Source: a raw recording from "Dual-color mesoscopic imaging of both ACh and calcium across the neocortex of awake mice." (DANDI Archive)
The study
The authors image acetylcholine and calcium together across the dorsal neocortex of awake mice, head-fixed but free to run on a wheel, to ask how acetylcholine release varies over space and time and relates to behavioural state and cortical activity. C57BL/6J mice received neonatal viral injections; as adults they are imaged through the intact skull.

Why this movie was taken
It is one excerpt of many, from spontaneous, grating and air-puff sessions; it was not chosen for its content. Left: ACh3.0 (extracellular acetylcholine), -0.5 to +1.0% dF/F. Right: simultaneous jRCaMP1b (neuronal calcium), -1.0 to +2.2%. Brighter is higher; both are haemodynamically corrected. Both hemispheres, anterior up (possibly rotated or mirrored); midline and surroundings masked. Small gratings, about 2 s each, start at 3.9 s (50% contrast), 10.9 (5%), 17.9 (5%), 25.0 (2%), 32.0 (5%), 39.0 (20%), 46.1 (5%) and 53.1 s (10%). Locomotion is scored 55.4-58.5 s; pupil area is 51-71% of session median until about 48 s, then rises to 169%. 200 frames, 0-59.7 s, about 0.3 s apart, each averaging three; spatially smoothed. No single cells; spatial scale not recorded.

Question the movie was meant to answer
Do the acetylcholine and calcium signals change over the minute, where, and is any change related to the gratings, locomotion or pupil size?

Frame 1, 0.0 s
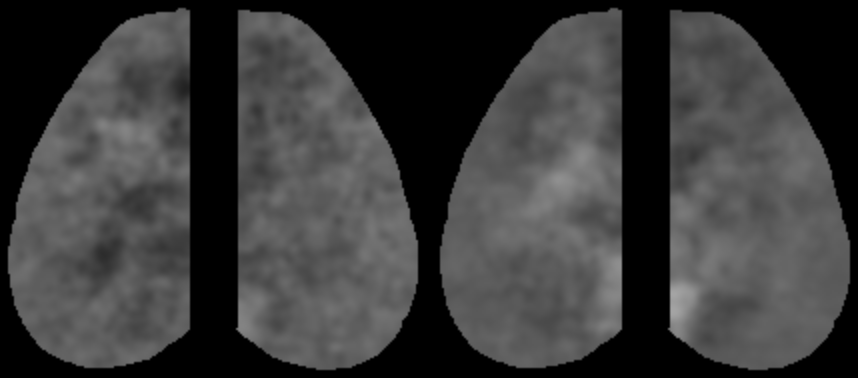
The dorsal cortex of this awake mouse is a sheet of excitatory and inhibitory neurons that receives acetylcholine mainly from basal forebrain axons. Released acetylcholine spreads locally, is cleared by acetylcholinesterase, and acts on muscarinic and nicotinic receptors to change excitability and gain. ACh3.0, a muscarinic receptor-based sensor, reports extracellular transmitter; jRCaMP1b reports pooled calcium from local somata and neuropil, a slow proxy for spiking. In other work, cholinergic axon activity rises with pupil dilation and running, whereas visual input drives occipital cortex more directly. The session therefore tests whether acetylcholine follows stimuli, arousal or local activity, and whether its release is uniform or regional.

No grating has appeared yet, and the small pupil suggests low arousal, probably quiet wakefulness. Acetylcholine is accordingly near baseline, with only shallow patches, the lowest in medial and frontal parts of one hemisphere. Calcium is also modest but more organised: posteromedial cortex, probably retrosplenial or adjoining medial visual areas, is raised on both sides of the midline, more strongly in one hemisphere, and a fainter band crosses central cortex in the other. These probably reflect spontaneous activity. Acetylcholine is only slightly raised at the stronger posteromedial site, so one frame cannot establish coupling, and residual noise or haemodynamics could contribute to the weak patches.

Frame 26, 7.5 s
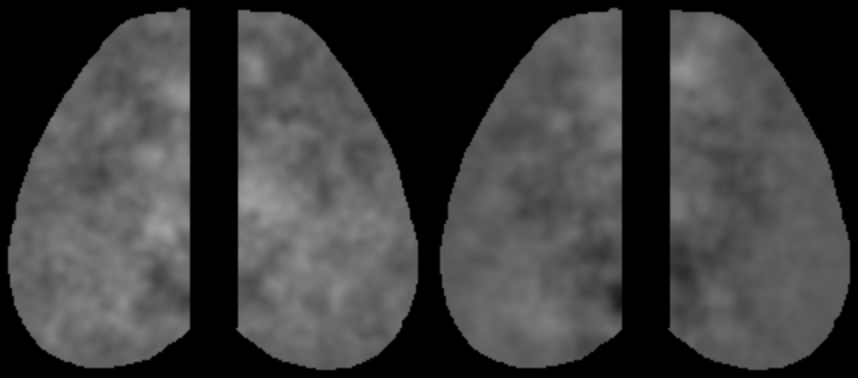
Cholinergic axons probably release two brief, synchronous bursts of transmitter, one before any grating and one as the first grating starts. ACh3.0 rises in both hemispheres from 1.2 s, peaks at 1.5 s at about 0.5% from medial frontal through parietal cortex, less at the lateral and far posterior edges, and is back at or slightly below baseline by 2.1-2.4 s. Such bilateral timing suggests shared basal forebrain drive, with rapid clearance by acetylcholinesterase. In other mice, brief facial twitches accompany most such phasic release (PMC13251989); none is scored here, and residual motion or blood-volume signal remains possible. The pupil stays small, so a constricted pupil does not guarantee steadily low acetylcholine.

The second burst, about 0.4% in medial central cortex on both sides, appears at 3.9 s with the 50% grating and has gone by 4.8 s. An alerting response is possible, but acetylcholine is near its peak within the first 0.3 s and the earlier burst needed no stimulus, so coincidence is as likely.

Calcium joins patchily: medial parietal cortex rises at 1.2 s while the far posteromedial edge stays low, and it rises only slightly at 3.9 s before medial parietal cortex falls at 4.2 s. No clear occipital response follows. By 7.5 s acetylcholine is only mildly raised medially, while posteromedial calcium is low.

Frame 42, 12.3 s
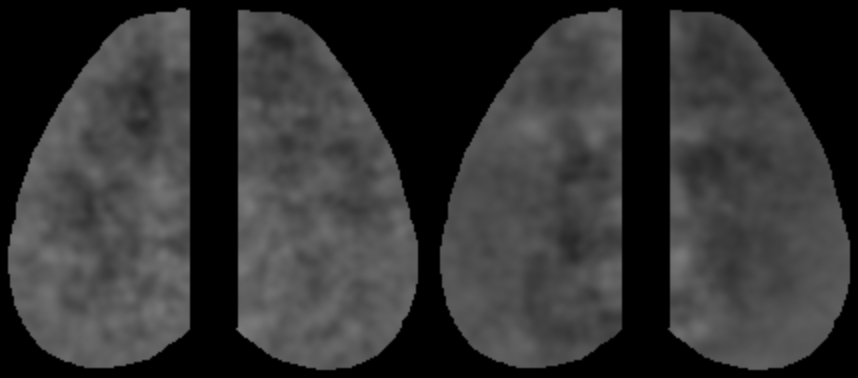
Basal forebrain axons probably fired another brief, shared burst. ACh3.0 is near baseline at 8.4 s, high across both hemispheres at 9.0 s, strongest along the medial cortex and sparing the far posteromedial edge, then back to baseline by 9.9 s. The burst falls about 3 s after the first grating ended and 2 s before the next, without scored running and with a small pupil, so an internal or small unscored movement trigger is more likely than vision. Loss this quick leaves residual motion or blood-volume signal possible.

Local neurons barely join in: calcium rises only weakly, most in medial parietal cortex, which argues against acetylcholine simply following cortical activity.

Around the 5% grating, medial neurons then rise and fall together about every 0.6 s. Calcium is raised in central and parietal cortex at 10.8-11.1 s, drops in medial parietal and posteromedial cortex at 11.4 s, rises there again on both sides at 11.7 s, and is low once more at 12.0-12.3 s. The first rise coincides with grating onset, but it is central to parietal and barely reaches lateral posterior cortex, so it does not look like a visual-cortex response. Acetylcholine stays within about 0.1% of baseline throughout, so these swings need no change in release.

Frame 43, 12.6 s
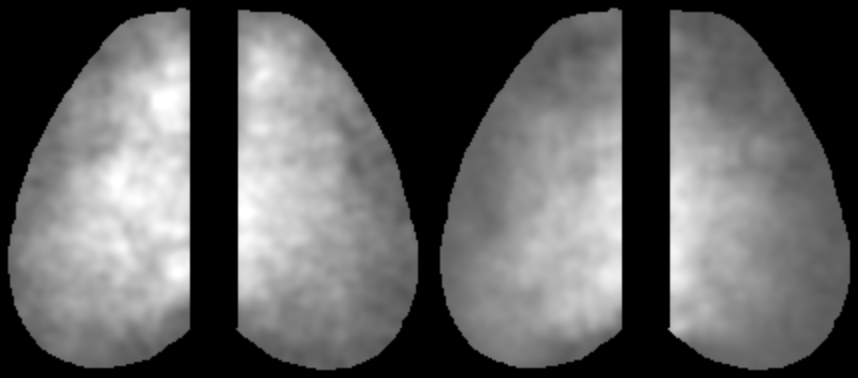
Cholinergic axons probably fire another shared burst, and this time cortical neurons join strongly. Within one 0.3 s step ACh3.0 goes from near baseline to high in both hemispheres, from medial frontal through parietal cortex, while the lateral and far posterior margins rise less. Calcium climbs in the same step and is concentrated in medial central, parietal and posteromedial cortex, probably including retrosplenial areas, at 1.2-1.5%; medial frontal cortex reaches only about 0.3% and anterior frontal cortex less. Acetylcholine therefore again extends further forward than the main calcium rise.

Neuronal participation evidently varies between bursts, so the weak calcium at 9.0 s was not a fixed separation of the two signals. A common arousal or movement-related input could drive both; one step cannot show which leads. The 5% grating is still on, but 1.7 s after onset and with a medial pattern, a direct visual response is unlikely. Running is unscored and the pupil small. So abrupt a shared rise could include motion or residual blood signal, though the frontal mismatch argues against a purely common artefact.

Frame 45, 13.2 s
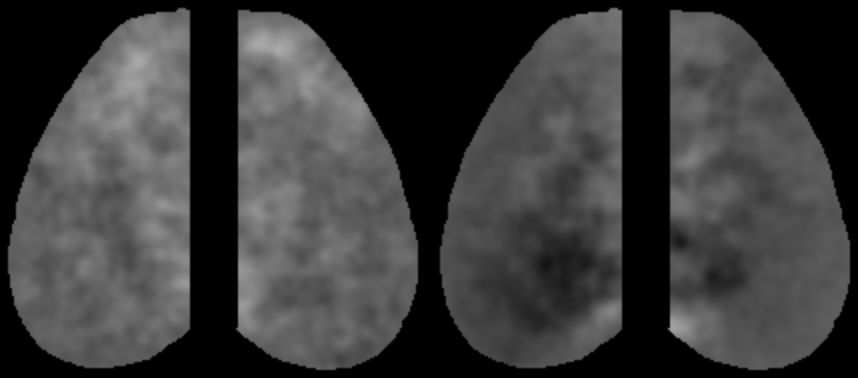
The burst ends quickly, and the posterior cortical neurons probably fall quiet together after it. By 12.9 s ACh3.0 is only moderately raised along medial cortex, and by 13.2 s it is near baseline with faint frontal remnants, consistent with release stopping and acetylcholinesterase clearing transmitter.

Calcium drops proportionally faster: by 12.9 s medial central and parietal cortex has lost about two thirds of its peak but is still raised at roughly 0.4%, then parietal and medial visual areas fall well below baseline by 13.2 s, while the far posteromedial edge, probably retrosplenial, stays raised, more clearly in one hemisphere. Such a trough could be a synchronous pause in firing after strong activity, as in other quiet animals. Acetylcholine has no matching trough, so the pause is probably set locally rather than by cholinergic withdrawal.

The grating ends around 12.9 s, but troughs at 9.9 and 11.4 s argue against an offset response. Losing two thirds of the signal in 0.3 s is faster than the half-decay of about 0.5 s measured for jRCaMP1b in mouse visual cortex (PMC4846379), strengthening concern that motion or imperfect haemodynamic correction contributed to the 12.6 s peak and this undershoot.

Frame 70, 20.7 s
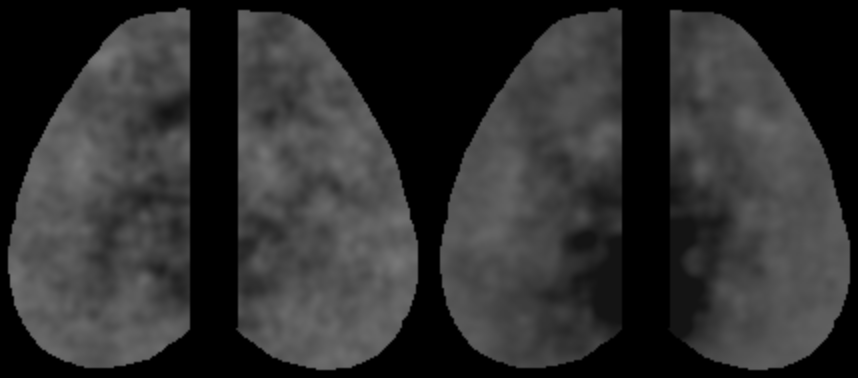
Basal forebrain axons probably delivered several more shared bursts against a falling acetylcholine baseline. ACh3.0 rises at 14.4 s, most in medial frontal cortex on both sides, is low again by 15.6 s, climbs from 16.2 s to a stronger peak at 17.1 s, and falls below baseline along medial cortex by 18.3 s. A short burst then interrupts this low at 18.9 s: central to parietal cortex rises to about 0.4% on both sides while anterior frontal cortex stays at baseline, and it has gone by 19.2 s. Release therefore need not be strongest frontally.

Calcium rises modestly in central and posterior cortex at 14.4 s, slightly at 17.1 s, and only returns to baseline there at 18.9 s, so neuronal participation again varies.

Posteromedial neurons, probably retrosplenial and medial visual, then fall quiet together. Calcium drops at 19.5 s, more in one hemisphere laterally, then deeply on both sides at 20.7 s, reaching the display floor, so its true depth is hidden. Acetylcholine is mildly low nearby, unlike at 13.2 s; weaker cholinergic drive might favour such pauses, but cannot be required for them. The 18.9 s burst comes 1 s into the 5% grating, and a stimulus contribution is possible, but calcium shows no occipital rise and a similar trough at 15.6 s came without a stimulus. Midline blood-volume residue could deepen the trough.

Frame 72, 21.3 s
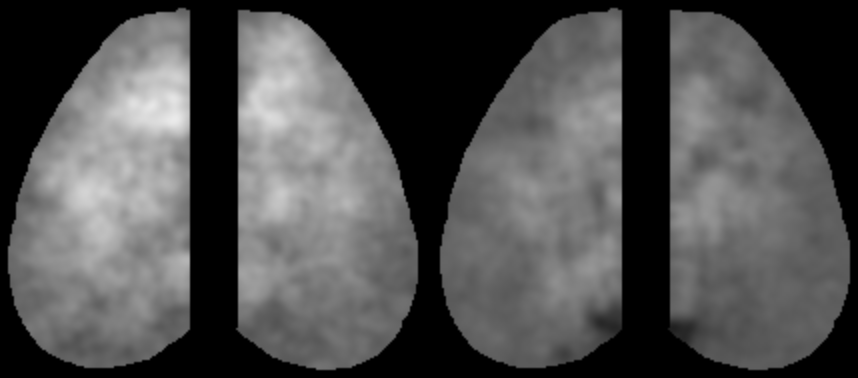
The cortex leaves its quiet phase abruptly: neurons on both sides become active together, and cholinergic axons release another shared burst that peaks slightly later. Calcium is highest at 21.0 s in medial frontal and central to parietal cortex, then has partly subsided by 21.3 s. ACh3.0 has already risen broadly at 21.0 s, but climbs further to 21.3 s, most in medial frontal cortex, probably secondary motor, where calcium was raised one step earlier. Medial frontal calcium is about as high as at 12.6 s, while central and parietal calcium reaches less than half as much, so frontal neurons take a larger share of this event. The far posteromedial edge stays low in calcium, so recovery from the pause is uneven.

A shared arousal or small movement-related input probably drives both. Local activity could also promote release, but both signals start within one 0.3 s step and the sensors differ in speed, so the later acetylcholine peak does not establish cause. The grating ended about 1 s earlier, and the frontal-central pattern does not suggest a visual response. Calcium's decline by about a third is no faster than jRCaMP1b itself decays, so it needs no artefact to explain it.

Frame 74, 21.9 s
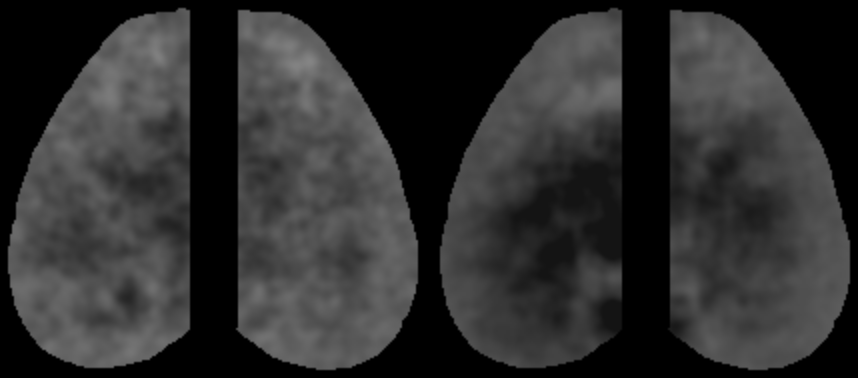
Cortical neurons probably fall quiet together within 0.6 s of the shared burst, while acetylcholine release stops. Calcium first drops below baseline at 21.6 s in central and parietal cortex on both sides and laterally in posterior cortex, more in one hemisphere. By 21.9 s the trough has deepened over central and parietal cortex on both sides, reaching the display floor in the more affected hemisphere. Frontal neurons stay near baseline and a small posteromedial patch is partly spared, so the pause is regional and reaches further forward than at 20.7 s.

ACh3.0 keeps only a medial frontal remnant at 21.6 s, then falls slightly below baseline in central cortex. Calcium starts dropping while acetylcholine is still raised, so cholinergic withdrawal is unlikely to start the pause, though sensor delays blur the order.

The grating ended 2 s earlier, and the pattern is not visual. Calcium passes from clearly raised to below baseline in one 0.3 s step, faster than jRCaMP1b should comfortably allow, so motion or uncorrected blood volume, perhaps from vessels dilating after the burst, may deepen the trough.

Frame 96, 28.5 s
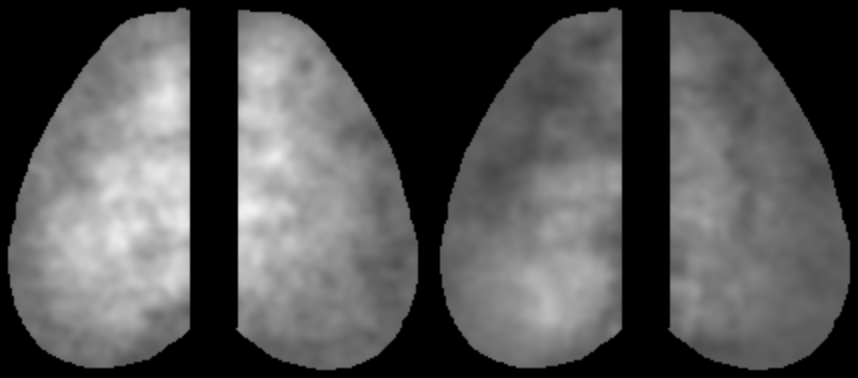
Cholinergic release probably keeps cycling through low and high phases, ending in one of the strongest bursts so far. ACh3.0 is lowest along medial cortex on both sides at 22.5 s and still well below baseline at 23.1 s, when calcium has recovered from its pause over most of cortex, so low acetylcholine does not hold these neurons silent. Because haemoglobin absorbs the sensor's green light strongly, delayed vessel dilation could deepen that trough.

A smaller burst peaks at 25.2 s. Calcium joins it briefly at 24.9 s in medial frontal and central cortex, then falls into a broad central to parietal pause at 25.8 s, and acetylcholine is low again by 26.1 s with the 2% grating still on. The burst straddles the grating's onset, but lateral posterior cortex shows almost no calcium rise and similar bursts occurred without stimuli, so the match is probably coincidence.

By 28.5 s acetylcholine is high from medial frontal to parietal cortex on both sides. Calcium rises in central and parietal cortex of both hemispheres, but in posterior, probably visual, cortex much more on one side, while anterior frontal cortex stays low. Both sensors respond about half as strongly in the other posterior cortex throughout, which explains part of this lopsidedness but not all. The burst comes about 1.5 s after the grating ended.

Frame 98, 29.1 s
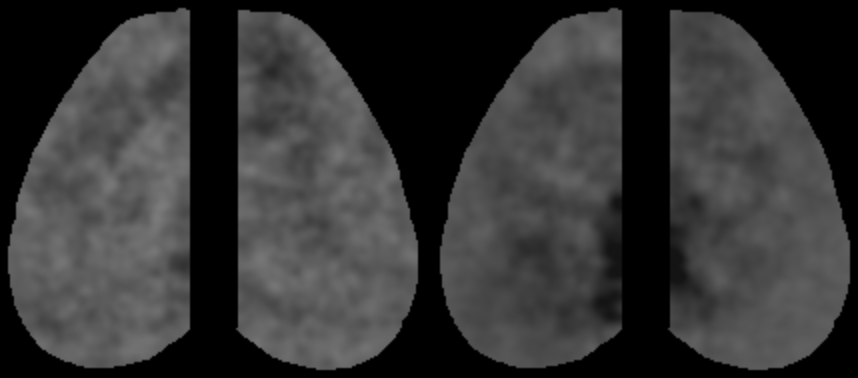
The shared burst ends, and posterior midline neurons probably fall quiet together, as after the bursts at 12.6 and 21.3 s. Calcium drops first: by 28.8 s most of cortex is near or below baseline, with only a small parietal remnant in the more active hemisphere and shallow troughs beginning beside the midline. By 29.1 s these deepen into a bilateral posteromedial trough, probably retrosplenial and medial visual cortex, about equally deep on the two sides. Lateral posterior cortex also falls below baseline, more in the hemisphere that had been more active. The pause is therefore symmetrical medially but could follow preceding activity laterally, although that hemisphere's sensors report larger swings in both directions.

ACh3.0 is still moderately raised at 28.8 s, then near baseline by 29.1 s and slightly low in frontal cortex, where calcium shows a shallower trough than posteriorly. Cholinergic withdrawal therefore again seems unlikely to start the pause. No grating is on, so a visual trigger is unlikely. Midline blood volume remains a possible contributor.

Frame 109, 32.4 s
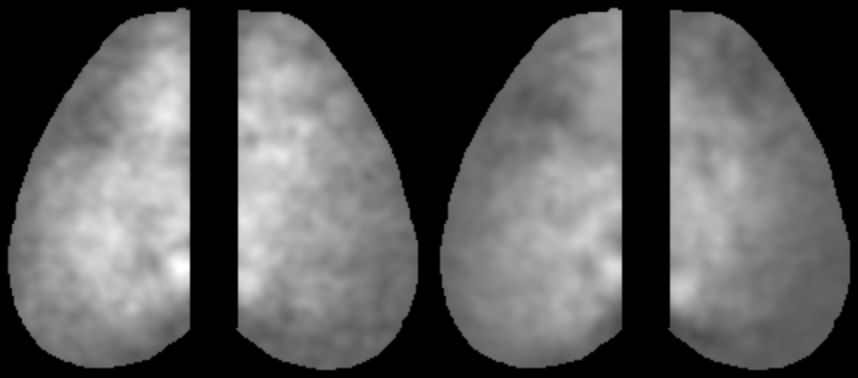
Cortical neurons recover from one pause, enter another, then join one of the strongest shared acetylcholine bursts so far. By 29.7 s the calcium trough is deepest in medial parietal cortex and has spread laterally, and ACh3.0 is now low there too and in frontal cortex. Calcium recovers by 30.3-30.6 s while frontal acetylcholine stays low, but drops again in central and parietal cortex at 31.2 s, with the trough more posteromedial at 31.8 s. Pauses can therefore occur without a large preceding cholinergic burst.

Neurons lead the next event: calcium jumps at 32.1 s to its highest level so far beside the parietal midline, with central and posterior cortex also high, when ACh3.0 has only begun to rise. By 32.4 s ACh3.0 is high from medial frontal to posterior cortex on both sides and calcium is still strong centrally and in parietal cortex, with lateral frontal cortex low. The delay may partly reflect the sensors' different speeds. The rise begins within 0.4 s of the 5% grating's onset, so a visual or alerting contribution is possible, but the broad medial pattern and similar bursts without stimuli favour spontaneous arousal or an unscored movement. Both signals are high at the same small posteromedial spots at 32.4 s, which could reflect local coupling or shared motion or vessel residue.

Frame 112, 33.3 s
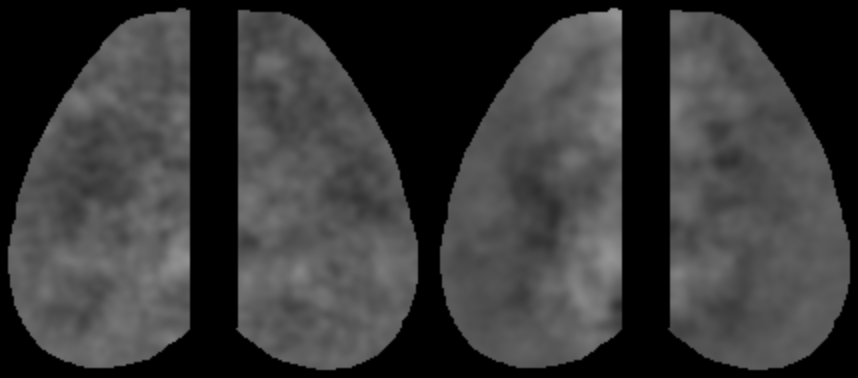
The shared acetylcholine burst ends while the 5% grating is still on, so release is not sustained by the stimulus. Cholinergic axons probably stop releasing across both hemispheres. ACh3.0 is still moderately raised at 32.7 s, keeps a mild posterior medial remnant at 33.0 s and is near baseline by 33.3 s, slightly low in central cortex. The last remnant is posterior rather than frontal as after earlier bursts, so the regional pattern of decline is not fixed.

Neuronal calcium falls sooner again, but the pause that follows is shallower and placed differently. By 33.3 s neurons are quietest in central to parietal cortex away from the midline, more in the previously more active hemisphere, whose posteromedial cortex is mildly raised. That patch could include a weak visual contribution, but it is one-sided and resembles earlier spontaneous activity.

Beside the midline, calcium swings from peak to local trough between 32.4 and 32.7 s, faster than jRCaMP1b should comfortably decay, which strengthens the case for motion or vessel residue in the shared posteromedial spots.

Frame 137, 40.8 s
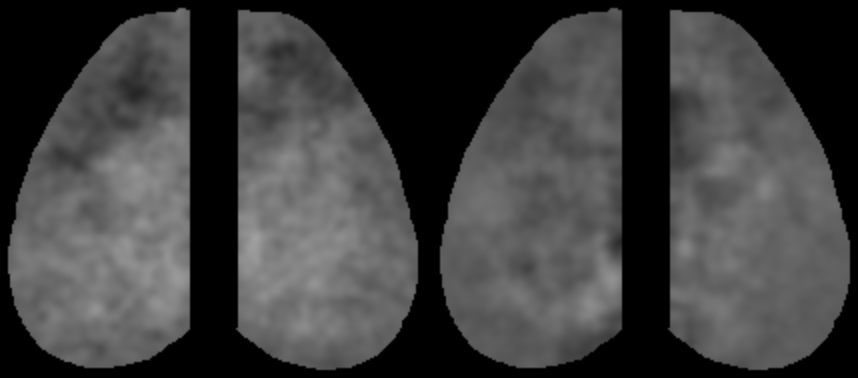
Cholinergic axons probably deliver one more shared burst, after which acetylcholine and neuronal activity separate clearly. ACh3.0 is low medially at 34.2-34.5 s, rises at 35.1-35.4 s to about 0.5% from central to parietal cortex on both sides, with moderate calcium, and has gone by 36.0 s. It then sinks to the display floor in medial parietal cortex at 36.6-36.9 s. One step later, at 37.2 s, neurons in central and parietal cortex are active on both sides while acetylcholine is still low, so local activity does not need raised acetylcholine. Blood-volume residue could deepen the low.

Between 38.1 and 40.8 s acetylcholine runs higher in central to posterior cortex than frontally, but the difference is usually only 0.1-0.3%, and posterior cortex is above baseline in only some frames. Regional release or clearance could cause this; frontal blood-volume residue is an alternative.

The 20% grating at 39.0 s probably drives visual cortex: at 39.3 s calcium rises in a focal patch of posterior cortex on one side, to about 0.6%, without the medial surge of a burst. It has nearly gone by 39.9 s with the grating still on. Acetylcholine rises only slightly at that time, so this response recruits no clear burst. Frontal calcium rises too at 39.6 s while posteromedial calcium falls, so background activity continues.

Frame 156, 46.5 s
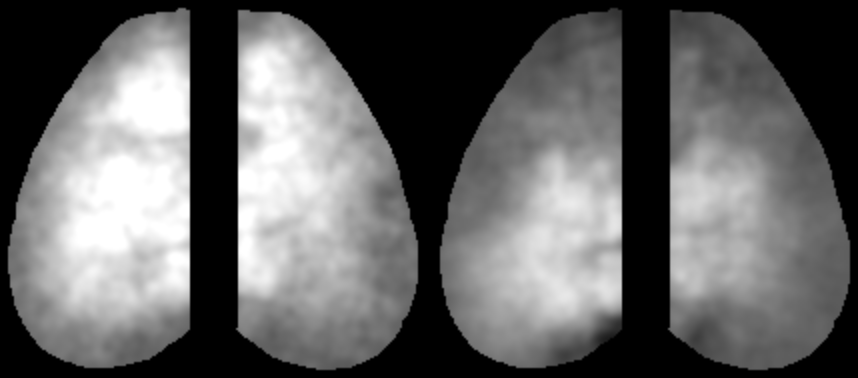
Cholinergic axons probably deliver three shared bursts in this interval, the last the strongest so far. At 41.1 s, just as the 20% grating ends, ACh3.0 rises to about 0.7% from frontal to parietal cortex on both sides, nearly matching the 12.6 s burst, with only modest calcium; the front-to-back bias vanishes. Acetylcholine is low again by 42.3 s, when medial parietal neurons are quiet.

At 42.9 s central and parietal neurons fire strongly on both sides, while acetylcholine climbs more slowly to a broad peak at 43.5 s, after calcium has fallen. Neuronal activity can thus precede peak release, although sensor speeds differ. Posteromedial neurons are quiet again at 44.7-45.6 s.

ACh3.0 then climbs from 45.6 s and reaches the display ceiling at 46.5 s from medial frontal to parietal cortex, hiding its true peak. Calcium rises strongly in central, parietal and posterior cortex on both sides, but stays low in anterior frontal cortex and at the far posteromedial edge. The 5% grating began at 46.1 s, but acetylcholine was already climbing before it, so the stimulus could add to the burst but did not start it. The pupil is slowly enlarging, and mean wheel speed around the burst is about 0.2 cm/s, so a small unscored movement or early arousal is plausible. Motion or vessel residue may contribute.

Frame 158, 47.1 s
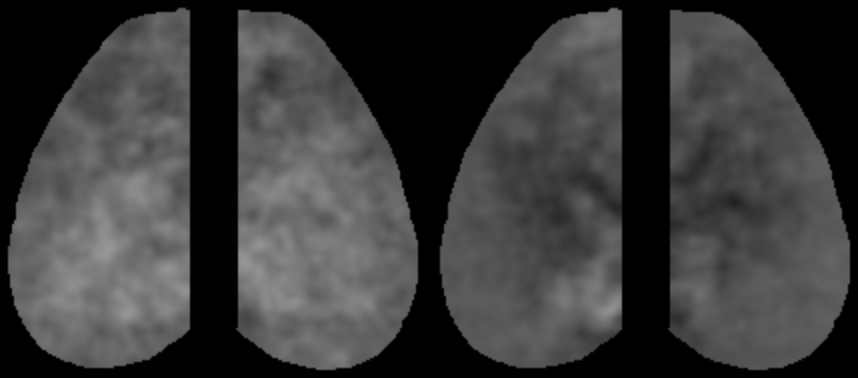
Even the strongest burst is brief: cholinergic axons probably stop releasing in both hemispheres while the 5% grating is still on. ACh3.0 falls from the display ceiling to moderately raised by 46.8 s and near baseline by 47.1 s. The mild remnant is central to posterior and frontal cortex is slightly low, resembling the decline after the 32.4 s burst. If this burst marked rising arousal, it did not become sustained release before the pupil's rise from about 48 s.

Neuronal activity contracts toward posteromedial cortex. At 46.8 s calcium persists in medial parietal and posterior cortex, more in one hemisphere, while lateral central cortex there is already low. By 47.1 s central and parietal neurons are probably quiet on both sides, leaving a posteromedial patch, mainly in the more active hemisphere. As at 33.3 s, a weak visual contribution is possible, but the patch continues the burst's own activity.

Thin, branching dark lines within the calcium trough suggest that vessel residue deepens it.

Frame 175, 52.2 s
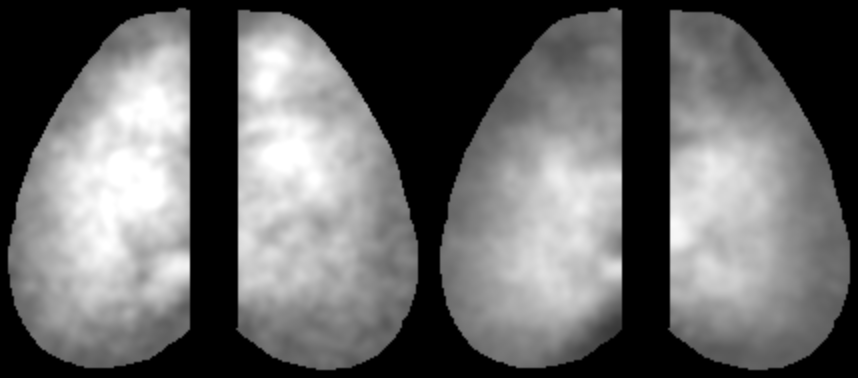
Cholinergic axons probably release another very large shared burst as pupil-linked arousal builds, after about 4 s of mostly low acetylcholine. ACh3.0 is low along medial cortex at 48.0 s, rises slightly across central cortex at 49.2 s, and is then near or below baseline, lowest frontally, through 51.6 s. The pupil rises to about 90% of its session median over 48-51 s, so its early dilation is not matched by raised acetylcholine, which weakens my suggestion that the 46.5 s burst began the arousal.

Medial neurons probably also quieten: calcium troughs line the midline from 48.9 s and reach the display floor in frontal and posteromedial cortex by 51.3 s. Dilating midline vessels could deepen them.

Both signals start to rise at 51.9 s, in central and parietal cortex first, while frontal calcium is still low. By 52.2 s ACh3.0 reaches the display ceiling in parts of frontal to parietal cortex on both sides, though over a smaller area than at 46.5 s. Central to posterior neurons join strongly and bilaterally, while anterior frontal calcium stays much lower. No grating is on and scored running is 3 s away, but wheel speed averages 0.9 cm/s over 51-54 s, so unscored movement or rising arousal is likelier than vision.

